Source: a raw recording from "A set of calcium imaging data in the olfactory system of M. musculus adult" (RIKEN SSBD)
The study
The authors use in vivo two-photon GCaMP imaging in the adult mouse olfactory system (sensory neuron cell bodies, their axon terminals in glomeruli, and mitral/tufted cell dendrites and cell bodies) to compare activity during nasal airflow and during odors.

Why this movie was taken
It is one trial (trial 3, field anterior3) of a series in which the same field is recorded repeatedly at airflow rates including 50, 100, 200 and 300 (probably mL/min); here the rate is 50. It shows mitral/tufted cell dendrites in olfactory bulb glomeruli. GCaMP brightens when calcium rises; the variant is not recorded. Both panels show the same 509 x 509 µm field, 1.99 µm per pixel. Left: fluorescence in gray, fixed contrast, lightly smoothed. Right: dF/F against the mean of 0-9 s, 4 µm blur: black no change, red +30%, yellow +80%, white +150% or more, blue -25%, cyan -50%. There are 104 frames, 0.429 s apart (3-frame running mean), from 0.0 to 44.2 s. Airflow times are not recorded; onset is estimated indirectly at about 13 s, and the end is unknown. There is no motion or bleaching correction, and single sniffs cannot be resolved; fast flicker or banding may be aliasing.

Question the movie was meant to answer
Does calcium in mitral/tufted dendrites change during nasal airflow at this rate and, if so, where, when and in which direction?

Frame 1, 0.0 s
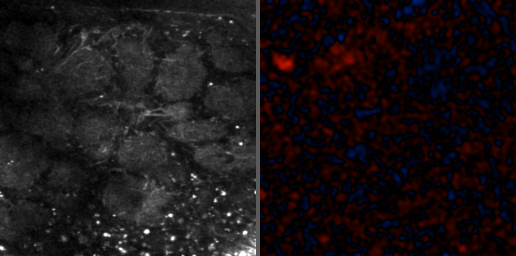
The glomerular layer of the olfactory bulb is at rest before the airflow, its mitral and tufted cell dendrites holding calcium near baseline. Each rounded patch of GCaMP-filled neuropil, roughly 60-120 µm across, is a glomerulus where these cells' apical tufts intertwine. Brighter fibres running between and over the patches are probably dendrite trunks and branches, and the dim gaps probably hold unlabelled periglomerular cells and glia.

From other work, sensory axons expressing one odorant receptor converge on each glomerulus and release glutamate onto the tufts, directly and through external tufted cells. Depolarization and back-propagating spikes then let calcium in, while periglomerular and short-axon cells restrain both the sensory terminals and the tufts. Many sensory neurons also respond to air pressure, so airflow alone might excite some glomeruli and, through lateral inhibition, quiet others. This trial tests that at a low rate.

Most glomeruli now differ from their own baseline only by noise-like speckle. One small focus in a glomerulus at the field's edge sits about 20-25% above it, with a weaker rise of roughly 7-15% in a neighbouring glomerulus. These are probably spontaneous or breathing-driven bursts, showing that baseline is not silent and that glomeruli can be active independently.

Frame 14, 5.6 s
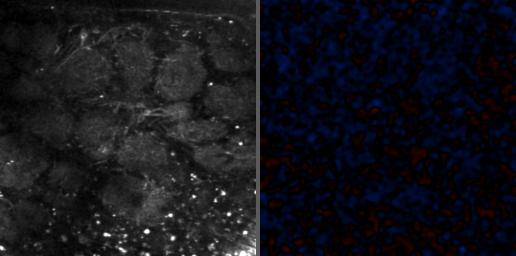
The mitral and tufted tufts keep producing brief bursts at rest, one glomerulus at a time, several seconds before the estimated airflow onset. The two tufts that began above baseline have mostly faded by 0.9 s. Around 2.6 s a different glomerulus, crossed by dendrites at the opposite side of the field, rises weakly, well under 30%, and is back near baseline by 3.9 s. Calcium clearance and GCaMP unbinding probably set these short decays. External tufted cells, which burst spontaneously in other recordings, or breathing-driven receptor input could trigger such events; sampling this slow cannot tell them apart.

Beneath the bursts, the field moves together from slightly above the 0-9 s mean to slightly below it by 4.7-5.6 s. Because glomeruli and the gaps between them share this small drift, shared network state, a slight focus change or bleaching explains it better than inhibition of particular glomeruli. An airflow response must therefore exceed both the bursts and the drift.

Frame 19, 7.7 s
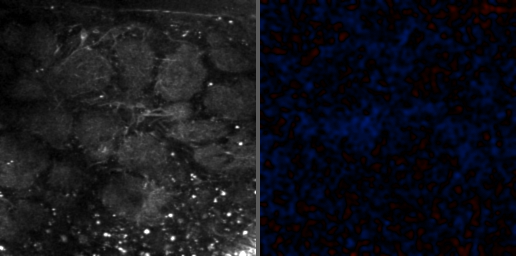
The mitral and tufted tufts are still at rest, with one weak, local event and no coordinated response. Calcium in a glomerulus at the field's edge climbs from about 5% below baseline to about 2% above around 6.0-6.4 s and has fallen again by 6.9 s. This fits the earlier isolated bursts, probably driven by external tufted cells or breathing. The large round glomerulus nearby shows only a patchy hint of a rise at 7.3-7.7 s, too faint to count as a second burst.

From 6.9 s, a middle strip of tissue settles about 5-7% below baseline, most clearly over the central glomerulus and the dendrites beside it. Periglomerular inhibition or a pause in spontaneous input could lower calcium there. However, the whole field is also 2-3% low and the dip crosses glomerular borders, so a slight focus change is at least as likely. Sideways tissue movement is under 0.2 µm, too small to explain it. Resting dendrites can therefore appear to decrease before airflow, which matters when judging any later suppression.

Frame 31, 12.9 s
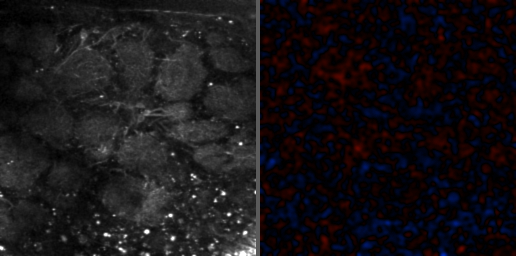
The mitral and tufted tufts drift back to baseline, with no convincing airflow response yet. The central glomerulus lies about 7% below its baseline at 8.6 s, stays about 4% low through 12.0 s and reaches baseline only by 12.9 s. A dip lasting about 5 s at one glomerulus is too long for a single breath or for scan banding; reduced spontaneous input, local inhibition or a slow focus change remain possible.

At 12.9 s, calcium is up by only 3-5% in the large round glomerulus beneath the superficial fibre and at a small focus bordering the central glomerulus, no more than the fluctuations seen earlier at rest. Several glomeruli lift together near the estimated onset, as they would if pressure-sensitive receptor neurons began to fire, but the field as a whole has merely returned from about 2% below baseline to zero, and the bright puncta dip. A shared fluctuation therefore explains it better. Repeat trials of this field at the same rate also show no rise by 12.9 s, so sensory drive has probably not yet reached the tufts.

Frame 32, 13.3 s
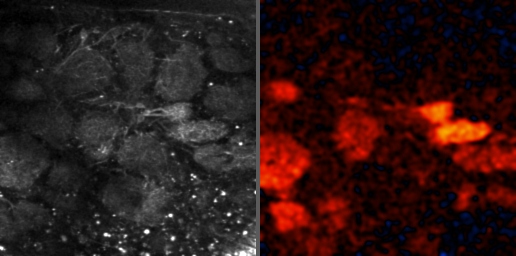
Calcium surges within one 0.43 s step in the mitral/tufted tufts of a subset of glomeruli, the first coordinated response and very probably the airflow onset, since three repeat trials of this field surge in the same step. Two adjoining glomeruli at the end of the central dendrite bundle respond most, to roughly 50% above baseline. The large edge glomerulus and the smaller ones above and below it rise about 25-28%, and the central glomerulus and one beside the strongest pair about 17%. The rises fill whole glomeruli and stop at their borders, and the tissue has shifted by less than 0.1 µm, so movement cannot explain them.

Near-synchrony across separated glomeruli suggests shared sensory drive, probably airflow-activated receptor neurons whose glutamate depolarizes the tufts, perhaps amplified by external tufted cells. Differences in receptor sensitivity or local inhibition could explain why many neighbours stay near baseline; none is clearly suppressed.

The large round glomeruli have risen only 3-5%. They may respond later or more weakly, although the slow line-by-line scan samples different parts of the field up to 0.4 s apart.

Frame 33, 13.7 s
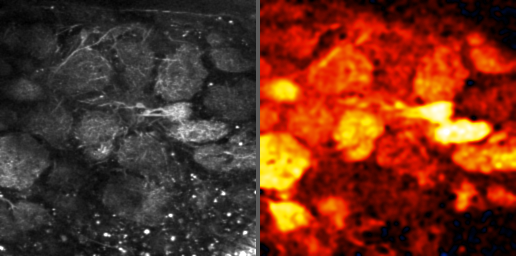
The airflow response grows and recruits most of the mitral/tufted tufts in the field. The strongest pair reaches roughly 120-135% above baseline, while the large edge glomerulus, its two smaller neighbours and the central glomerulus climb to about 70-80%. The large round glomeruli jump from near baseline to about 40%, so they do respond, but later or more weakly. Less sensitive receptor input or slower recruitment through external tufted cells could explain this, although the running mean and the line-by-line scan both blur the order.

Calcium also rises in the dendrite bundle entering the strongest pair, to about 75%, and in a fibre over a large round glomerulus, to about 20%. Spikes back-propagating along dendrites probably contribute, suggesting that excitation is not confined to the tufts.

The gaps rise about 10-30%, perhaps from fine dendrites or out-of-focus light. The broad glomerulus near the bright puncta responds least, about 12-16%, and no glomerulus is clearly suppressed.

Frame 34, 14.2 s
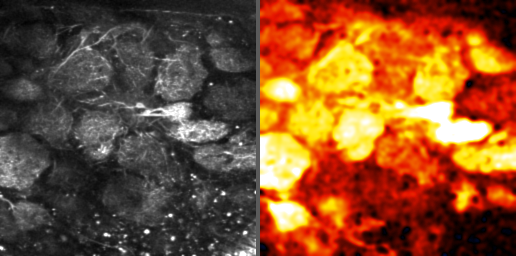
Calcium keeps climbing in the mitral/tufted tufts, so excitation is still outpacing calcium clearance and inhibition. The strongest pair passes the 150% display limit, so its true size is hidden. The large edge glomerulus, its smaller neighbours and the central one reach roughly 100-150%, and the large round glomeruli catch up to about 80-100%. The order of strength has barely changed, which fits fixed differences in receptor input better than excitation spreading from a source. The three-frame mean could also stretch an abrupt onset into this ramp.

The dendrite bundle brightens farther from its tuft, supporting spike-driven calcium entry along the dendrites.

The glomerulus bordering the strongest pair rises only to about 30%, and the broad one near the bright puncta still less. Such weak neighbours show that the response is selective, perhaps through weak sensory input or strong periglomerular inhibition. None falls below baseline. The gaps rise mainly among the strong responders, probably through fine dendrites or scattered light.

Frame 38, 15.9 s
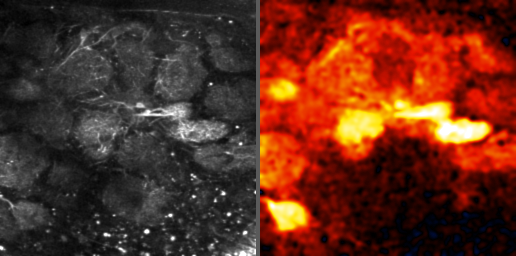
The mitral/tufted response peaks around 14.6 s and then fades, with calcium clearance and probably inhibition now exceeding entry. The fall is 5-20% of peak in most glomeruli by 15.0 s and steep by 15.9 s, when the large round glomeruli are down from 100-118% to 33-43%, and the weak glomerulus below the dendrite bundle is back near baseline.

Decay differs between glomeruli. The large edge glomerulus drops from about 145% to 42%, while the central one, similar at peak, still holds about 97%. The strongest pair, part of its dendrite bundle and the two small glomeruli near the edge also stay high. The same contrast appears in three repeat trials, so it belongs to the glomeruli rather than to chance. Indicator decay alone would not readily separate them; sensory input or periglomerular inhibition probably differs, and glutamate input onto the tufts does adapt differently between glomeruli during odors [PMC8059884].

Receptor adaptation or feedback inhibition could cause the decline. Airflow ending is less likely, because in a rate-300 trial of this field many glomeruli stay raised until about 23-24 s. Faint dips among the bright puncta are too small to show suppression.

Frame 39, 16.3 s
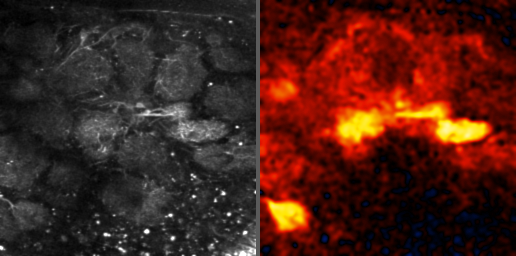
Calcium keeps falling in the mitral/tufted tufts, and the field-wide response narrows to a few glomeruli where excitation has lasted longest. In this 0.43 s step the large edge glomerulus and the large round ones sink to about 20-23% above baseline, and the fibre over a large round one fades with its tuft. The strongest pair and its dendrite bundle drop to roughly 70-90%, while the central glomerulus keeps about 75%, mainly in its core.

The two small edge glomeruli, both still high at 15.9 s, now part: the upper falls from about 80% to 44%, while the lower falls more slowly, from about 105% to 78%. Because the same indicator decays quickly in one, the lower's slower fall suggests continuing receptor input or recurrent excitation among its tufts, although slower clearance there is possible. Stronger receptor adaptation or periglomerular inhibition could quiet the upper one.

The weak glomeruli near the bright puncta sit within a few percent of baseline, with scattered dips too small and patchy to show suppression.

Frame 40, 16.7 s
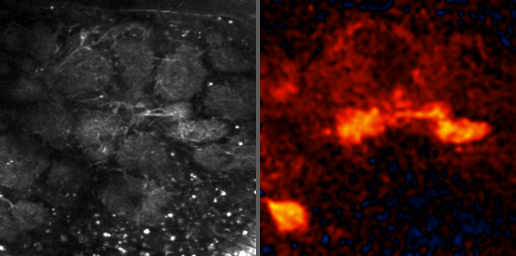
Calcium now falls steeply in all the remaining mitral/tufted responders, so the longest-lasting excitation is weakening too. In this one step the central glomerulus drops from about 75% to 47%, and the strongest pair and its dendrite bundle fall to roughly 35-50%. The lower small edge glomerulus slips from about 78% to 58%, so its tufts show a delayed decline rather than a plateau.

The upper small edge glomerulus loses nearly half of its remaining rise, the central one over a third and the lower small one a quarter. Clearance and indicator unbinding alone should give similar fractions if calcium entry had stopped everywhere, so entry is probably still tapering in the slower ones, unless they clear calcium more slowly. The glomeruli may differ mainly in when excitation ends.

The large round and large edge glomeruli are down to about 10-14%. Dips over the weak glomeruli and bright puncta reach only about 1-2%, too small to show lateral inhibition.

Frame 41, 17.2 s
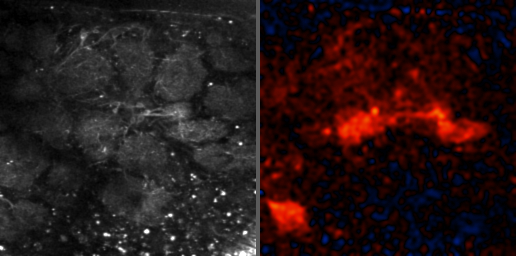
Calcium is draining from the last mitral/tufted responders, probably as most entry ends and clearance plus GCaMP unbinding take over. In this step the central glomerulus falls from about 47% to 29% above baseline, and the lower small edge glomerulus from about 58% to 31%, now as fast as the others. Its excitation probably just ended later.

Within the strongest pair, the elongated glomerulus loses over half its rise, to about 22%, while its partner at the dendrite bundle's end loses only a quarter and keeps about 35%. The pair's members therefore shared drive at onset but not the same recovery. A spot roughly 10-15 µm across at the central glomerulus's border barely falls, staying near 43-48%. Its size suits a juxtaglomerular or tufted cell body, where clearance is often slower than in fine dendrites, though a thick dendrite is possible.

The large edge and round glomeruli are within 5-10% of baseline. Faint dips remain patchy and reach the surface edge, so they do not show suppression.

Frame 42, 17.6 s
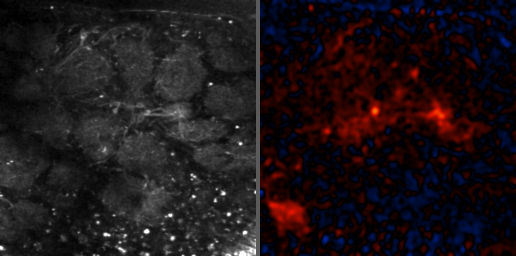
The mitral/tufted tufts are nearly back to rest, and the calcium that remains is concentrated in a few compact structures. In this step the central glomerulus falls from about 29% to 12% above baseline, and the elongated member of the strongest pair to about 9%, as expected if most entry there has stopped.

The spot at the central glomerulus's border stays near 43% while the tuft beside it fades. This strengthens the case for a cell body or thick process, where a low surface-to-volume ratio slows clearance, although continued firing of that one cell is possible. A branched patch where the dendrite bundle meets its tuft also holds about 30% as the bundle's middle dims to about 8%, perhaps because thick dendrites converge there.

The lower small edge glomerulus loses about a third of its rise, to roughly 20%, while the central and elongated ones lose nearly 60%. Residual input or slower clearance could explain its lag. Dips are slightly more widespread but reach only a few percent within glomeruli and are not confined to them, so suppression remains unproven.

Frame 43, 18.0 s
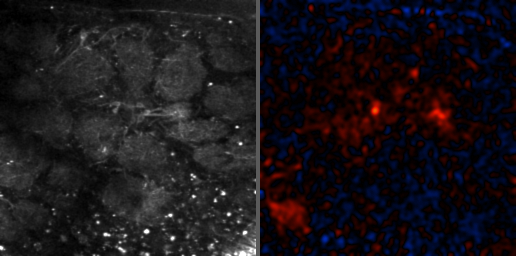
Calcium has almost cleared from the diffuse mitral/tufted neuropil, and the remainder of the response is held in compact structures. In this step the central glomerulus fades to roughly 7% above baseline, and the elongated member of the strongest pair and the middle of the dendrite bundle are at 3-4%. The spot at the central glomerulus's border slips only to about 37%, and the branched patch where the bundle meets its tuft to about 24%.

A second, weaker spot between two large round glomeruli also holds at about 20% while the tissue around it fades. Two slow foci at glomerular borders fit juxtaglomerular or tufted cell bodies, or thick processes, with slow clearance, although continued firing remains possible.

The lower small edge glomerulus still lags at about 13%, across its whole tuft, so slow cell bodies alone cannot explain it; residual input could. Slight dips spread, but still cross glomeruli, gaps and the surface edge. The tissue has now shifted sideways by about 0.4 µm, which can create such dips along bright edges but does not account for the slow foci.

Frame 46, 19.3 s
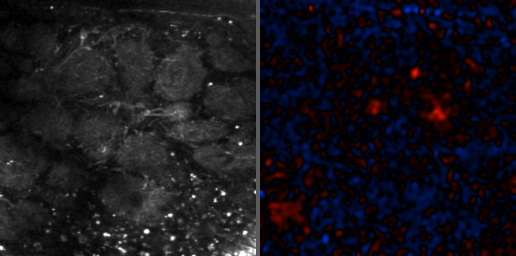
The diffuse mitral/tufted neuropil has returned to rest: the central glomerulus is within noise by about 18.9 s, leaving calcium raised in three compact places and one whole tuft. Airflow is probably still on, since a rate-300 trial of this field stays excited well past this time, so its excitation has most likely adapted or been restrained.

The two border spots now behave differently. The one at the central glomerulus falls from about 37% to 16% above baseline, as slow clearance from a cell body or thick process predicts. The one between the large round glomeruli stays near 20-25% for the full 1.3 s. In repeat trials the same spot also lingers near 20-30% here, so this is a stable property of that cell or process. Continued firing could explain it, though very slow clearance could mimic it. The branched patch at the dendrite bundle's end slips only to about 20%.

The lower small edge glomerulus eases to about 7% throughout its tuft, so any residual input is weakening. Shallow dips still cross tissue borders, favouring drift over suppression.

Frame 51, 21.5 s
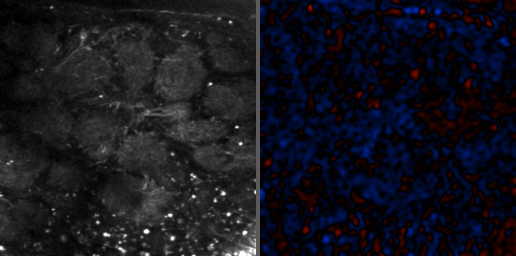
The mitral/tufted tufts complete their recovery, with no sign of sustained airflow excitation, and the last compact calcium signals fade on different schedules. The lower small edge glomerulus fades into the noise by about 20.2 s, so any residual input there has ended. The spot at the central glomerulus's border is also within about 3% of baseline by then. The branched patch at the dendrite bundle's end holds near 16-20% until 20.2 s, then falls to about 3% by 21.5 s. That hold followed by a drop suggests weak activity ending, more than smooth clearance. The spot between the large round glomeruli keeps about 25% to 20.2 s and sinks to about 13%, so its plateau was not lasting.

A small dip of roughly 8-10% persists from 20.2 s at the central glomerulus's lower border. It remains after allowing for the 0.5 µm sideways shift and recurs in repeat trials, so reduced firing or inhibition is a real candidate; but a focus shift that also repeats could mimic it, since broad shallow dips again cross gaps and glomeruli. At 21.5 s a rise of a few percent spans the elongated glomerulus and its neighbour; one time point cannot distinguish renewed drive from fluctuation.

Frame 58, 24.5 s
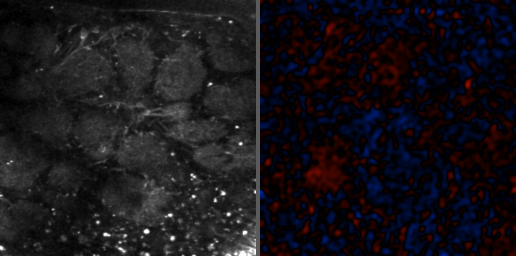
The mitral and tufted tufts fire another isolated event, then begin a weak rise in glomeruli that were quiet. The elongated glomerulus climbs only to about 5% above baseline at 22.3 s, mainly within that tuft, and is in the noise by 22.7 s, like the small bursts before airflow; repeat trials lack it at this time, so it is probably spontaneous.

A small glomerulus bordering the bright puncta then ramps up from about 23.2 s to 8-9% at 24.5 s, and a glomerulus between the large round ones adds about 4% from 24.0 s. This climb is slower and far smaller than the 13.3 s surge, and the strongest pair takes no part. It recurs at nearly the same time in repeat trials, and in a rate-300 trial the sustained excitation collapses between about 23.5 and 24.5 s. The rise therefore probably follows the end of airflow, as release from inhibition or returning breathing-driven input.

The dip along the central glomerulus holds at 8-10% to about 23 s, reaches about 6% in the glomerulus below at 23.2 s, then eases by 24.5 s. Local inhibition during airflow could explain it, but a focus shift remains plausible.

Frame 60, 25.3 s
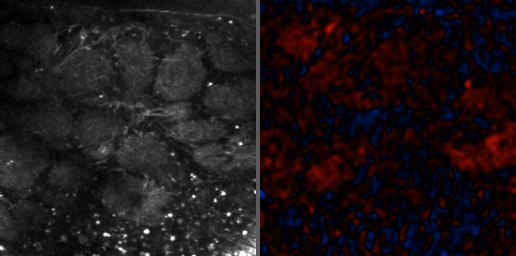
The weak mitral/tufted activity spreads to more glomeruli, with a different pattern from the 13.3 s response. In the first 0.43 s step, two adjoining tufts at the field's edge, beyond the strongest pair, rise from about 2-3% to 7-11% above baseline; a dim tuft near the superficial dendrites at the opposite side reaches about 6%. Both sites brighten only slightly more by 25.3 s, to 8-13%, when fainter rises appear in several other tufts. The small glomerulus bordering the puncta merely holds near 8-9%.

The same glomeruli brighten at the same time in three repeat trials, whereas the small resting bursts before airflow do not repeat. Shared, stimulus-locked drive therefore fits better than independent bursting. Coming just after the probable end of airflow, it may be rebound as inhibition lifts, or breathing-driven input returning; some neurons around glomeruli respond to odor offset in other recordings [PMC3578271]. The strongest pair stays near baseline, so this is not a weak repeat of the airflow response.

The dip shrinks to a patch by the central processes, and the glomerulus below recovers, as released inhibition or a focus shift reversing would produce.

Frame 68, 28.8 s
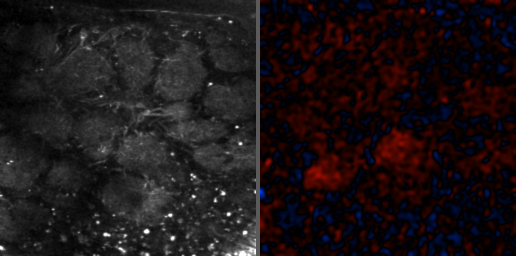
The weak mitral/tufted activity passes from one set of glomeruli to another, without repeating the airflow response. The adjoining pair at the field's edge and the dim tuft near the superficial dendrites hold at about 7-12% through 25.7 s, then fade to about 3-5% by 27.0 s. Meanwhile the glomerulus below the dendrite bundle, one of the weaker airflow responders, builds from about 26.6 s to 10% above baseline. The small glomerulus bordering the puncta weakens from about 11% to 6-7% around 27.0-27.9 s and rises to about 12% by 28.8 s, and another edge glomerulus reaches about 7% at 28.3 s.

This handover repeats: in three other trials the tuft below the bundle also brightens late, after the edge pair. Independent bursting of external tufted cells would not keep that order, so glomeruli probably recover at their own pace after airflow, set by local inhibition or by how fast receptor input returns. Because the tuft below the bundle raises calcium now, its brief airflow response probably reflects little sensory drive or strong inhibition then, rather than insensitive GCaMP.

Dips near the central processes have nearly gone, leaving no clear suppression.

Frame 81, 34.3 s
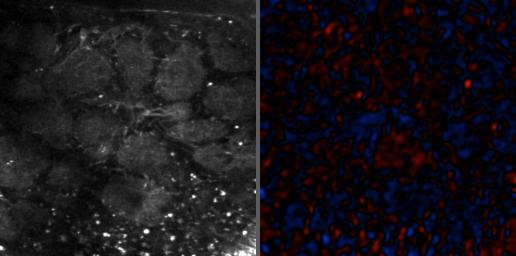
The mitral and tufted tufts return toward rest, with a few more weak, local events. Calcium below the dendrite bundle and in the small glomerulus bordering the puncta falls from 10-12% above baseline to 2-3% by 30.5 s. The tuft below the bundle then rebuilds from about 5% at 31.3-32.2 s to 8-9% at 32.6-33.5 s, before fading to about 3% by 34.3 s. The small glomerulus stays at 2-4%. A dim edge glomerulus beside the strongest pair rises to about 7% at 30.0 s and 5% at 33.0-33.9 s, and one beside the central glomerulus to about 5-6% at 31.3-32.2 s.

These events touch different glomeruli at different moments, and the second rise below the bundle is weaker or absent in repeat trials, so local spontaneous drive fits better than anything locked to airflow. Single external tufted bursts are much shorter in other recordings, so each rise probably reflects a cluster of bursts or slowly varying breathing input.

A dip of about 3-5% lingers over the central glomerulus. Reduced spontaneous input is possible, but the tissue has moved about 0.6-0.7 µm sideways, so displacement contributes.

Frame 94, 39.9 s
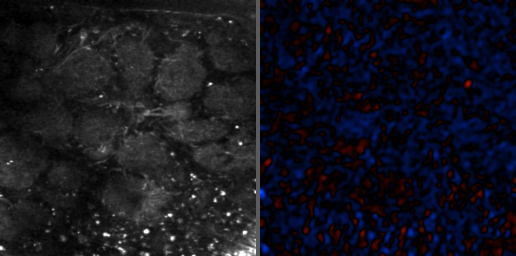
The mitral and tufted tufts settle back to rest as the last slow event ends, and airflow excitation does not return. The glomerulus below the dendrite bundle lingers at only 3-4% above baseline to about 35.6 s and is in the noise by 36.5 s, as expected once its weak drive stops and calcium is cleared. The small glomerulus bordering the puncta shows a comparable hint, about 4%, at 35.2 s only, too small and brief to establish shared drive.

The central glomerulus stays about 4-6% below baseline throughout, and by 39.9 s a shallow dip of about 3% covers much of the field. Glomeruli and gaps dip together, so a focus change or lower network-wide activity fits better than lateral inhibition of particular tufts. Bleaching fits poorly, because the field was already about 3% low at 8.6 s and has not fallen steadily since. A bright punctum's lasting paired gain and loss at its edges agrees with the tissue's steady sideways displacement of about 0.7 µm.

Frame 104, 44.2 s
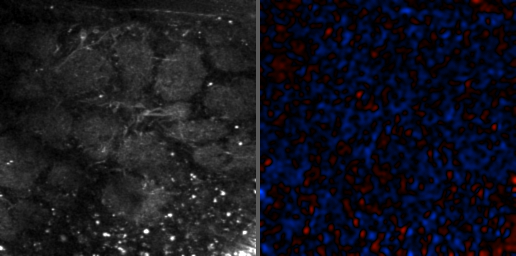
The mitral and tufted tufts end the trial at rest. A patch at the margin of the dim tuft near the superficial dendrites shows a hint of a rise from about 42.9 s, reaching only 3-4% above baseline by 43.3-44.2 s, no larger than the fluctuations before airflow. External tufted bursting or breathing could cause it, but it is too small to count as a clear event. The glomerulus below the dendrite bundle stays at or slightly below baseline.

The shallow dip over the field eases slightly by 42.9-43.3 s and partly returns by 44.2 s, unlike steady bleaching; focus or network state fits better. The tissue remains displaced sideways by 0.6-0.8 µm, so small changes at bright puncta still cannot be read as calcium.

Across the trial, airflow excitation produced one broad but unequal calcium rise, peaking near 14.6 s and mostly gone by 19 s, then weak rises of about 10% at 24-29 s. Repeats of both at the same times in other trials make the link to the stimulus strong. Adaptation or inhibition best explains the first response's brevity. No glomerulus was convincingly suppressed, though the central glomerulus's lower border dipped by about 8-10% near 20-23 s.

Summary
Sensory axons release glutamate onto mitral/tufted tufts within glomeruli. Depolarization and spikes let calcium in, while local interneurons restrain both terminals and tufts. That circuit is known from other work; this movie shows only the calcium.

From 0 to 12.9 s the tufts were near rest, with weak bursts in single glomeruli and a field-wide drift of a few percent. At 13.3 s calcium surged in several separated glomeruli at once. By 13.7 s most were active, with an adjoining pair and its dendrite bundle strongest, so the shared drive probably reached tufts and dendrites together. Calcium peaked near 14.6 s, beyond the display limit in the strongest pair, then fell at different times in different glomeruli. At 17.2 s the strongest pair, the central glomerulus and one small edge glomerulus still held 20-35%; by about 19 s most neuropil was at rest, and the last compact traces faded by about 22 s. From about 23 to 30 s, slow rises of about 10% passed through other glomeruli in a staggered order, followed by a few weaker local events until about 36 s. The trial ended near rest.

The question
Largely answered. Calcium in mitral/tufted dendrites clearly rises, starting at 13.3 s, peaking near 14.6 s and mostly gone by 19 s. The 13.7 s frame shows where: most glomeruli and a dendrite bundle, very unequally, with the weakest peaking at only 20-35%. The rises follow glomerular borders, far exceed the resting bursts and come while the tissue is still to within 0.1 µm, so movement cannot explain them. Three further trials of this field at the same rate surge in the same 0.43 s step with nearly the same ranking of glomeruli, so the rise is locked to the stimulus. A no-flow control is lacking and airflow times are unrecorded. Adaptation or inhibition probably ended it, rather than airflow stopping, because in one trial at rate 300 excitation lasted until about 23-24 s. The direction is upward. No glomerulus is convincingly suppressed; the best candidate is a dip of about 8-10% at the central glomerulus's lower border near 20-23 s, which repeats across trials but could be a repeated focus shift.

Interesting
1. Glomeruli with similar peaks ended their responses differently: at 15.9 s the large edge glomerulus kept about 30% of its peak, the central one about 65%. Repeat trials show the same contrast, so it belongs to the glomeruli. Receptor adaptation or periglomerular inhibition may differ; glutamate input onto tufts adapts unequally between glomeruli during odors [PMC8059884]. The difference is clear, its cause uncertain. Image receptor axon terminals, and block GABA receptors locally.

2. Several weaker airflow responders, including the small glomerulus bordering the puncta and the one below the dendrite bundle, brightened by about 10% at 24-29 s, just after airflow probably ended. Timing and glomeruli recur in three other trials, unlike the resting bursts, so this is probably an offset response: rebound from inhibition, or breathing-driven input returning. I am fairly sure it is stimulus-locked, unsure of the mechanism. Vary the airflow duration and record respiration.

3. Compact spots outlasted their surrounding tufts, notably at the central glomerulus's border (17.2-19.3 s). They persist after allowing for tissue movement and recur in repeat trials. They may be cell bodies or thick processes clearing calcium slowly, or cells still firing. The persistence is fairly sure, their identity is not. Targeted electrical recording and a z-stack would tell.

